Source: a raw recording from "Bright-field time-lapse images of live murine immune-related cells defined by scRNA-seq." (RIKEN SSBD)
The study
The depositors filmed single live mouse cells, isolated each with an automated cell picker and profiled it by single-cell RNA sequencing, which gave its type. One set covers three cell lines (T cell, leukemia, hematopoietic progenitor); the other covers primary peripheral blood mononuclear cells (CD4+ T, CD8+ T and B cells).

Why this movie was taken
It is one of many in the blood-cell set, made to pair live images with sequencing-defined types, and was not chosen for any event. It shows one primary cell typed as CD4+ T; any other cell in view is of unknown type. No treatment, stimulus or control is recorded; strain, medium, temperature and substrate are not given. Greyscale bright field, one focal plane, Nikon Ti2-E, 20x objective, no fluorescent marker: brightness is optical contrast and depends on focus. 30 frames, 1 min apart, 0 to 29 min. The field is 32 x 32 µm, enlarged 4x to 0.08 µm per pixel (original 0.32 µm), so fine detail is limited; contrast is fixed and no frames were averaged or dropped. The crop appears re-centred on the cell each frame (inferred), so travel cannot be read from position, and neighbours or debris may shift because the crop moves.

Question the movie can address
What, if anything, changes in the shape, outline and optical texture of this cell and its immediate surroundings over 29 min?

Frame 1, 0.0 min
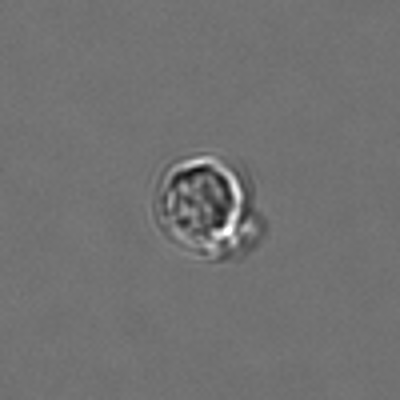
The subject is a single primary mouse CD4+ T cell, typed afterwards by its transcriptome. A resting CD4+ T cell is mostly nucleus, wrapped in a thin rim of cytoplasm, with a cortex of actin and myosin beneath a membrane folded into microvilli. In other work, such cells stay round in suspension. When chemokine or adhesion signals polarise them, actin drives a front forward while myosin gathers the rear into a uropod. No stimulus is recorded here, so the movie asks what the cell's surface and interior do unprompted over half an hour.

At the start the cell is compact, about 7–8 µm across, as expected for a small lymphocyte. Its edge is continuous and refractile over most of the perimeter, suggesting an intact boundary, and its mottled interior probably reflects clumped chromatin plus organelles, which bright field cannot separate. The cell is not symmetric, though: the outline is slightly angular, and one side carries a faint, low-contrast lobe about 2 µm wide beside small refractile granules. This lobe could be a lamellipodium or uropod, a membrane bleb, or attached debris or a platelet. A protrusion should extend, retract or move around the cell, whereas attached debris should keep its form.

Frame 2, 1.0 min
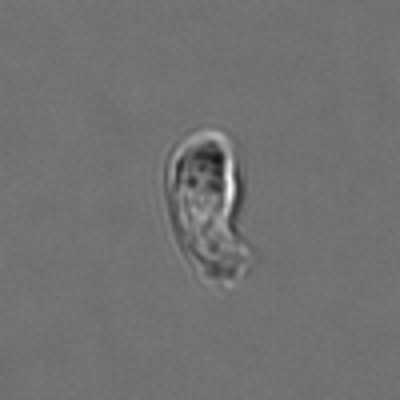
The T cell has polarised, or has at least come into view as a polarised cell. Within a minute its compact body has become a bent, elongated one, about 12–13 µm long and 5–6 µm wide. Lengthening while narrowing fits actomyosin redistributing existing volume rather than swelling, with folded membrane probably supplying the extra surface. A loosely attached cell tipping from end-on to side-on could look similar, and one interval cannot exclude that.

The two ends now differ. One is smooth, rounded and refractile, with the strongest internal contrast, and perhaps holds much of the nucleus. The other, on the side where the lobe was, is low in contrast with an irregular, knobbly margin, beyond a concave flank. The lobe now appears continuous with the cell, which favours a protrusion over attached debris. The irregular end could be a thin, actin-driven front or a trailing uropod; with the crop re-centred, shape alone cannot say which way the cell is heading.

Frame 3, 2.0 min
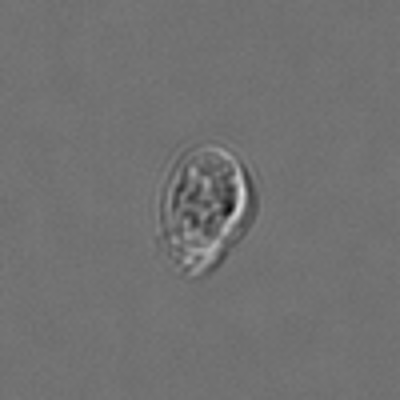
The T cell is still remodelling, and its elongation is partly reversing: it has drawn in to about 10–11 µm and widened to about 6.5–7 µm. Shortening while broadening fits actomyosin tension pulling an extended end back and redistributing the contents, with no need for volume loss.

The knobbly end has narrowed into a short, granular taper that now points toward the opposite flank, and the body's pronounced bend is gone. A change of form this large further weakens the attached-debris reading. The taper resembles a uropod, but without a travel direction that is a guess, and a roll about the long axis could also swing the end across.

A low-contrast fringe borders the formerly concave flank, but it lay on this same side at 0 and 1 min, when the cell had other shapes. It is therefore probably optical shading rather than a new lamella. The strong contrast at the rounded end has given way to mottling across the body, so nucleus and organelles may have shifted, or the cell tilted through focus.

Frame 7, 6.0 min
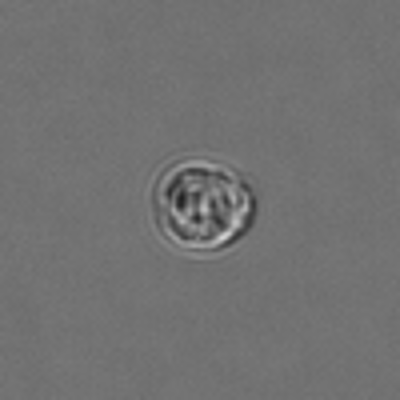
The T cell is cycling between rounding up and protruding rather than holding a stable polarity. It pulled in its granular taper within a minute, becoming a compact body about 7 by 8 µm. It stayed compact through 4 min, then at 5 min put out a blunt, smooth process about 2–2.5 µm long; by 6 min that was gone and the cell was nearly round, about 7 µm across.

The process was evenly dark beside the mottled body, so organelles and nucleus were probably largely excluded. That fits an actin-filled lamellipodium. A bleb, pushed out by pressure and retracted by myosin, could also come and go this fast, though its squarish outline favours actin. Tipping alone explains this poorly, but the round views could be partly end-on.

The dark fringe has kept to nearly the same side through all these shape changes, as optical shading would and a lamella carried by a turning cell would not. The continuous refractile edge gives no sign of rupture.

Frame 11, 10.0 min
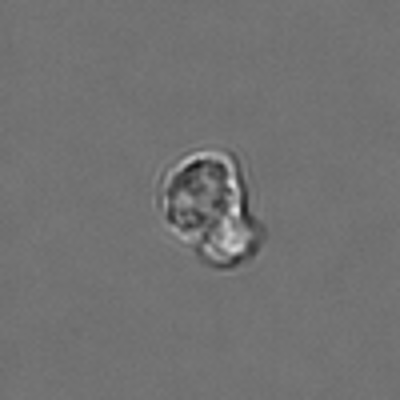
The T cell has left its rounded phase and is building a third asymmetry, after the elongation at 1–2 min and the short process at 5 min, which supports the cycling I described. It stayed nearly round at 7 min, became a smooth oval with a tiny spur at one end at 8 min, and by 9 min carried a refractile knob about 1.5–2 µm across on another part of its edge. Within the next minute a lobe about 4 µm wide stood there, while the body narrowed to roughly 6 by 7 µm, as if contents had moved into it.

The lobe lacks the body's dark mottling, so the nucleus has probably stayed behind the notch where they join. Its internal ridges and uneven margin suggest folded, actin-rich membrane, such as a ruffling lamellipodium, more than a smooth pressure-driven bleb. A uropod remains possible without a travel direction. Growth from the knob argues against fixed debris, though a particle or fragment drifting into focus is not excluded. The spur and knob may be separate attempts, or one site moved as the cell turned.

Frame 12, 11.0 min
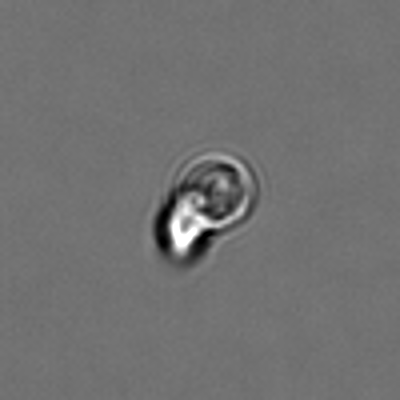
The T cell now has a thick, tapering process on a rounder body, so its asymmetry has persisted but changed form. The ridged lobe of a minute ago has given way to a strongly refracting cone, roughly 4–5 µm long, about a quarter-turn around the perimeter. The cell may have rolled or pivoted, carrying the lobe with it, or withdrawn one lobe and built another; one-minute sampling cannot separate these.

The cone's bright core and heavy dark flanks suggest a process that is thick or tilted out of the focal plane, since the body's rim stays fairly sharp. That weakens my flat, ruffling lamellipodium reading for this stage and makes a myosin-contracted uropod more plausible, though without a travel direction this remains a guess. The body, now about 6.5 µm across, still holds the mottling, so the nucleus has probably stayed there. A ring about 1 µm wide at the junction could be a vesicle, a membrane fold or a focus effect.

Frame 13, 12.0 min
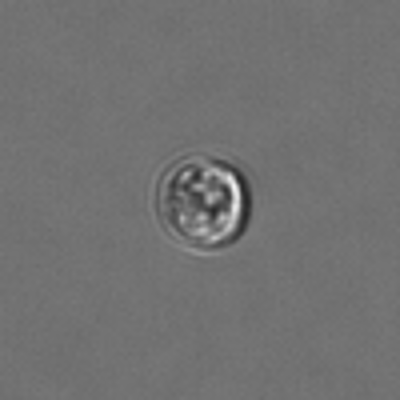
The T cell has rounded up again, losing its thick process within one minute and completing a third protrude-and-round cycle. It is now a nearly circular body about 7–7.5 µm across, with no stump where the cone stood. The body has broadened from about 6.5 µm, which fits cytoplasm and membrane being drawn back in, probably by cortical actomyosin tension once the process lost its actin support. The cell could instead have tipped so that the process lies along the optical axis, above or below the body.

Such a brief process weakens my reading of a uropod, which usually lasts as long as a cell stays polarised.

Coarse mottling now fills the profile, so the nucleus and organelles have probably rearranged, or a different face is in focus. The ring at the junction can no longer be picked out. A broad refractile crescent lies on the same side as the fringe of the earlier round phases, so it is probably shading at a steep margin rather than a structure left by the cone. The outline remains continuous, with no sign of lysis.

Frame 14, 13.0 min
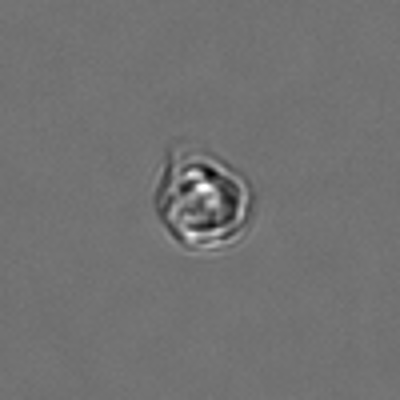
The T cell was round in only one frame, so for less than two minutes, and is protruding again: a thin, dark-edged flap now runs along one flank and ends in a free tip about 1.5–2 µm beyond the body. A sheet this thin, free of mottling, is probably an actin-driven ruffle or lamella seen partly edge-on. A fine trailing strand or a drifting fragment would be harder to reconcile with its smooth join to the flank.

The flap's tip stands a little more than a quarter-turn around the perimeter from where the cone was, and it is far thinner. It looks more like a new protrusion than the cone tipped back into view, although a roll during the unseen minutes could have carried the old site round.

The body is still about 7.5 µm across but angular, suggesting uneven cortical tension or local adhesion. The thick crescent has faded, so the margin has probably changed slope or focus. Contrast now gathers in an inner rounded region with a paler rim, possibly nucleus within cytoplasm, though defocus rings could mimic this.

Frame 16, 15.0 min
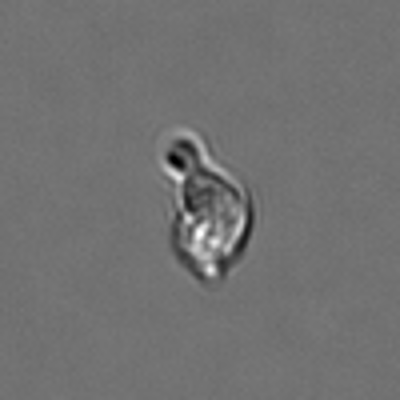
The T cell has rounded up and polarised again, now more strongly than at any time since the first few minutes. It withdrew or hid its flap by 14 min, becoming a smooth, mottled disc about 7–7.5 µm across. One minute later it was about 12 µm long and 6 µm wide, with a knob roughly 3 µm across on a narrow neck at one end and a blunt taper holding refractile granules at the other.

The round profile was wider than the elongated body, so simple end-on tipping explains this poorly unless the body is flattened. Cortical actomyosin has more likely squeezed the existing volume lengthwise, drawing on folded membrane.

A knob behind a constricted neck resembles a uropod, though a pressure-driven bleb could also form within a minute. It lies on the flap's side, so a polarity axis may persist through the round phases, but re-centring prevents a test of direction. The knob's strong contrast suggests that it is thick or out of focus; the body's mottling suggests that the nucleus stayed there.

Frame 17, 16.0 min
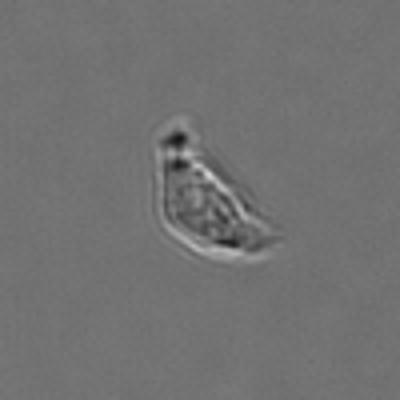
The T cell has held its polarity for a second minute and now has two unlike ends, which suits front-rear organisation better than the brief protrusions before. It is still about 12–13 µm long and 6 µm wide, but its outline has become a bent wedge with nearly straight flanks. Such edges suggest cortical tension between the ends, perhaps with local adhesion holding them apart.

The blunt end has become a pale, pointed process about 2–3 µm long, largely free of mottling. It is probably a thin actin-driven front. The knob has lost its neck and merged into a tapered, strongly refracting cap. Its persistence at the same end modestly favours a uropod over a bleb, although the merging could be contents flowing back into the body, and travel direction remains untested.

The bright granules have given way to finer mottling and a sharper rim, so organelles may have moved, or the cell may have flattened or shifted through focus.

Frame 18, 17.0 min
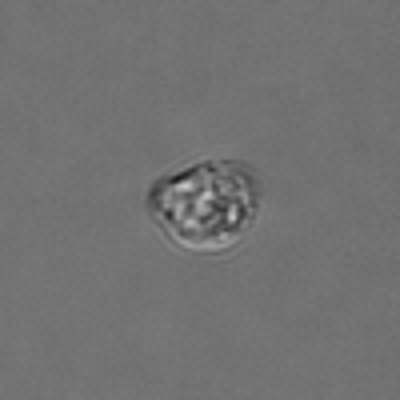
The T cell has abandoned its two-ended shape within a minute, drawing in both the pale pointed process and the refractile cap at the other end. It has shortened to about 8.5–9 µm while broadening to 7–7.5 µm, and its projected area has fallen by more than a quarter. That fits cortical actomyosin pulling the same contents back into a rounder, taller body once a supporting actin front or local adhesion was lost, with no need for volume loss. Tipping could contribute, but alone it explains the broader profile poorly.

The retreat weakens my reading of established front-rear polarity, including the uropod: this organisation was seen in only two consecutive frames.

Rounding is incomplete. A blunt, low-contrast corner about 1–1.5 µm long remains on the capped side, perhaps its remnant or a new protrusion, and a faint fringe borders the opposite flank. Coarse mottling fills the body again, as in earlier round phases, probably because the thicker cell stacks nucleus and organelles along the light path, although focus may have shifted.

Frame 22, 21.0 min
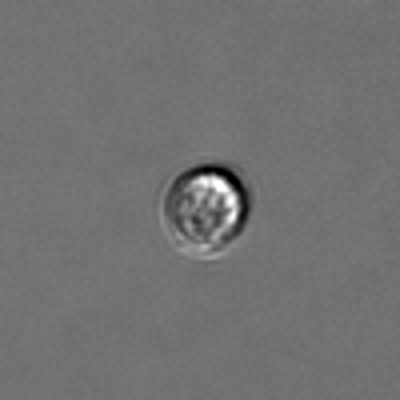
The T cell has stayed compact for about four minutes, finishing its rounding gradually and making only small edge changes. At 18 min it was a smooth oval still tapering on the side of the blunt corner, so the corner was more likely a remnant being drawn in than a new process. The cell then became squarish, with a rim about 1–1.5 µm wide along one flank and a tiny corner spur. At 20 min it was egg-shaped, about 8 by 6.5 µm, with a small ragged nub, and it is now nearly circular, about 7–7.5 µm across.

Actin probably still pushes locally, but cortical tension seems to prevent each effort from growing into a long process. The rim may be thin cytoplasm or a lamella beside the nucleus, though a membrane fold is possible.

The projected area has hardly changed since 17 min, so most of the rounding-up was already done. The body's contrast has reversed from the earlier compact phases: at 18, 20 and 21 min its centre is bright inside a dark rim. The cell probably sits at a different height, perhaps after loosening adhesion, or focus has drifted, so these textures cannot be compared directly with the earlier ones.

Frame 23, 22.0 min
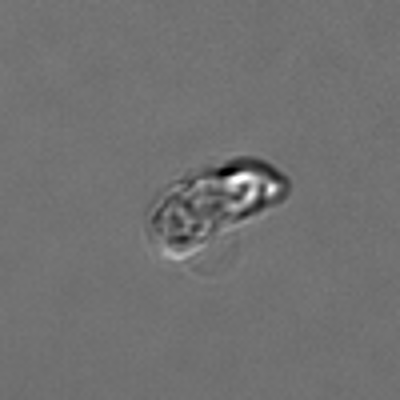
The T cell has broken its four-minute compact phase and polarised again within one minute, lengthening to about 11–12 µm while narrowing to 5–5.5 µm. Cortical actomyosin is probably squeezing the contents lengthwise as actin or local adhesion holds the ends apart. Its projected area has also grown, which fits a spherical cell flattening or lying down and using folded membrane; tipping alone cannot easily explain it.

The ends differ again. One is a tapered, strongly refracting cap, probably thick or tilted out of focus, and could be a contracted uropod. The broad opposite end shows fine mottling and may be flatter, containing some of the nucleus and organelles. Without a travel direction, front and rear remain guesses.

A faint, nearly featureless semicircle now extends about 2–3 µm from one flank near the broad end. It could be a very thin actin-driven lamella or a clear bleb; an out-of-focus fold or diffraction edge is also possible. Its persistence would help decide.

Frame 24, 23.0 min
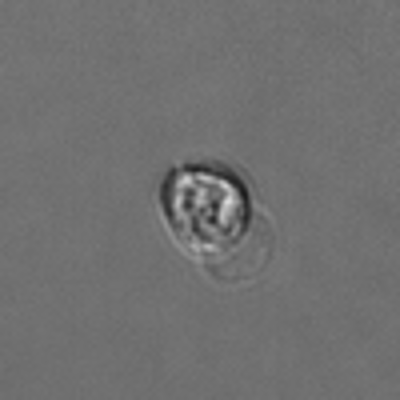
The T cell has pulled in its elongated shape within a minute, returning to a compact body about 7–7.5 µm across while the faint semicircle beside it has persisted. The tapered cap is gone, so this polarity, like the earlier episodes, was short-lived. Cortical actomyosin has probably drawn the contents inward again; mottling now fills the body inside a steep, refractile margin.

The semicircle is clearer and broader, about 6 µm wide, still reaching 2.5–3 µm beyond the body with a smooth, nearly circular edge. Its persistence makes a simple diffraction edge unlikely. It could be a clear bleb, or a very thin lamella spread on the substrate and left out as the body contracted. Its lack of contents fits both. A separate object is also possible, such as a red-cell ghost partly uncovered as the T cell moved, since mouse red cells are about this size. The body's preserved contrast gives no clear sign of lysis.

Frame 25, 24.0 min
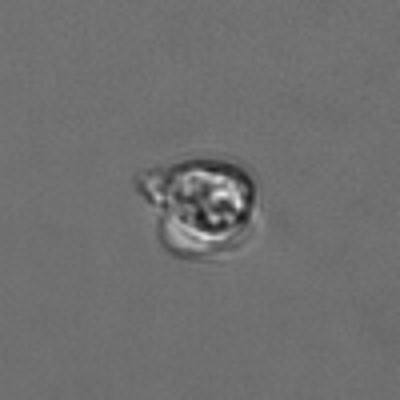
The T cell is still compact, but its surface is now active at two neighbouring sites: a clear cap along one flank and a new granular knob beside it. The faint semicircle seen a minute ago has become this cap, or been replaced by it. The cap lies partly around the perimeter from the old site, reaches only about 1.5–2 µm beyond the body, and has a brighter interior and darker edge.

The closer fit to the body favours a cell-derived bleb or lamella over a red-cell ghost, though a ghost sliding beneath the cell could look similar. Stronger contrast suggests that the cap is thicker or in better focus. The mottled body ends sharply at its inner border, so nucleus and organelles are probably excluded.

The knob, about 2–2.5 µm long on a narrow junction, is ragged and refractile. It could be folded membrane gathered by cortical contraction, perhaps a brief uropod, or attached debris turned into view.

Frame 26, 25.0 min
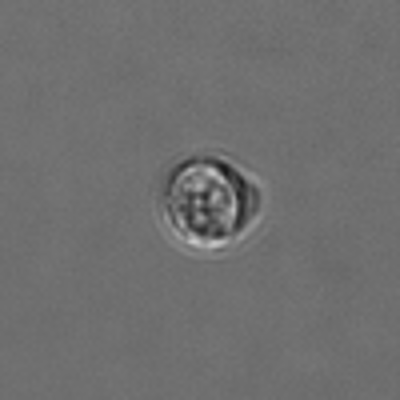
The T cell has cleared both protrusions within a minute and rounded up again, leaving a body about 7 by 7.5 µm across with one small shoulder. The ragged knob has left no stump, and no fragment is visible nearby, so retracted, folded membrane is more likely than attached debris, although it could have turned out of view. The clear cap has also gone from its flank, and no empty disc remains in the field. This further weakens the red-cell ghost reading and favours a bleb or lamella reabsorbed as cortical actomyosin tightened.

The new shoulder is blunt, nearly free of mottling and only about 1–1.5 µm beyond the body, on the flank roughly opposite the knob. It could be a fresh actin-driven protrusion or bleb, or the old cap carried around by a roll; one interval cannot separate these.

A smooth oval border now encloses the mottling, perhaps nucleus and organelles inside a thin cytoplasmic rim, though refraction at a steep margin could mimic it. The outline remains continuous, with no sign of lysis.

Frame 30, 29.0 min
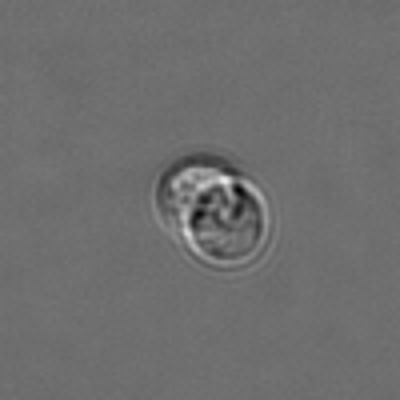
The T cell has grown the small shoulder into a major lobe and then apparently moved some of its contents into it. By 26 min the shoulder had become a smooth, nearly clear bulge about 5–6 µm wide, set off from the mottled body by a sharp notch; such rounding fits a pressure-driven bleb better than a ruffling sheet. Coarse texture entered this side by 27 min, while the cell became a broad oval, about 9 by 7 µm.

The cell now has two unlike parts: a sharply rimmed, round lobe about 6–6.5 µm across, and a granular cap behind a bright waist. The lobe's darkest structures lie near the waist, and its far half is still nearly smooth. Part of the nucleus may have followed the cytoplasm into the lobe, but its dark interior and bright rim reverse the cap's contrast, so a difference in height could explain much of the darkness. Another lymphocyte in the same set, typed as a B cell, repeatedly forms a similar smooth lobe beside a granular part, which favours the cell's own remodelling over overlap with a second object; a roll could still mimic it.

The movie ends with the cell still remodelling, its outline intact, and no single front-rear axis established.

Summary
This CD4+ T cell repeatedly changed shape without settling into a lasting front and rear. In other work, lymphocyte shape reflects a balance: actin pushes membrane outward, cortical actomyosin pulls contents inward, and folded membrane supplies surface. The same balance probably operates here, though no molecule was labelled.

From a compact form at 0 min, the cell elongated at 1 min, shortened at 2 min, was compact at 3–4 min, put out a short process at 5 min and was nearly round by 6 min. It formed a ridged lobe at 10 min and a thick cone at 11 min, looked round at 12 min, then showed a flap at 13 min. It stretched to about 12–13 µm, with two unlike ends, at 15–16 min, but by 17 min had lost that form and more than a quarter of its projected area. After a compact phase at 18–21 min it elongated again at 22 min. A clear extension was visible beside it at 22–24 min. From 25 min a shoulder grew into a bulge, leaving a two-part cell at 29 min. No lysis was evident.

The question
Partly answered. Shape and outline clearly change: compare the compact cell at 0 min, lobed at 10 min, elongated at 15 and 22 min, and two-part at 29 min. Most large forms lasted only one or two frames. Texture also changes, but part of this is optical: the compact cell was darker-centred at 3–9 min and bright-centred with a dark rim at 18, 20 and 21 min, as expected if its height or the focus shifted. A fringe that keeps mostly to one side whatever the cell's shape is probably shading. Nothing can be firmly assigned to nucleus or organelles. The surroundings stay largely empty; the main exception is the faint extension at 22–24 min, probably part of the cell. The movie cannot give travel, volume, adhesion or cause, and one-minute sampling leaves rolling and rebuilding hard to separate.

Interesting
1. Polarity was brief and recurrent with no recorded stimulus (1, 15–16, 22 min). Of three other CD4+ cells from the same set, one also alternated between round and elongated forms while two stayed nearly round, so the behaviour is neither unique nor universal. It could be an excitable cortex lacking a stabilising cue, or a response to handling, substrate or serum: in human naive T cells, serum rich in S1P gives only transient polarisation in a minority, whereas CCL21 gives stable polarity (PMC10562802). I am confident of the shape changes, not the cause. Test with F-actin and myosin reporters every few seconds, inhibitors, and ICAM-1 with or without serum and chemokine.

2. A nearly featureless semicircle appeared beside the cell at 22 min and a clear cap at 24 min. It could be a bleb or thin lamella; a red-cell ghost is less likely. Confidence is low to moderate. Test with membrane and F-actin labels at sub-second intervals: in Arp3-depleted mouse cytotoxic T cells, F-actin followed a new bleb's membrane by only about 1 s (PMC7028084).

3. Parts of the cell show opposite contrast: bright-cored with dark edges, or dark-cored with bright rims (11, 15, 29 min). They may lie at different heights, suggesting a weakly attached cell moving in three dimensions, or differ in contents, as if part of the nucleus entered the final lobe. Confidence is moderate for height, low for nuclear transfer. Test with z-stacks and a live nuclear dye.

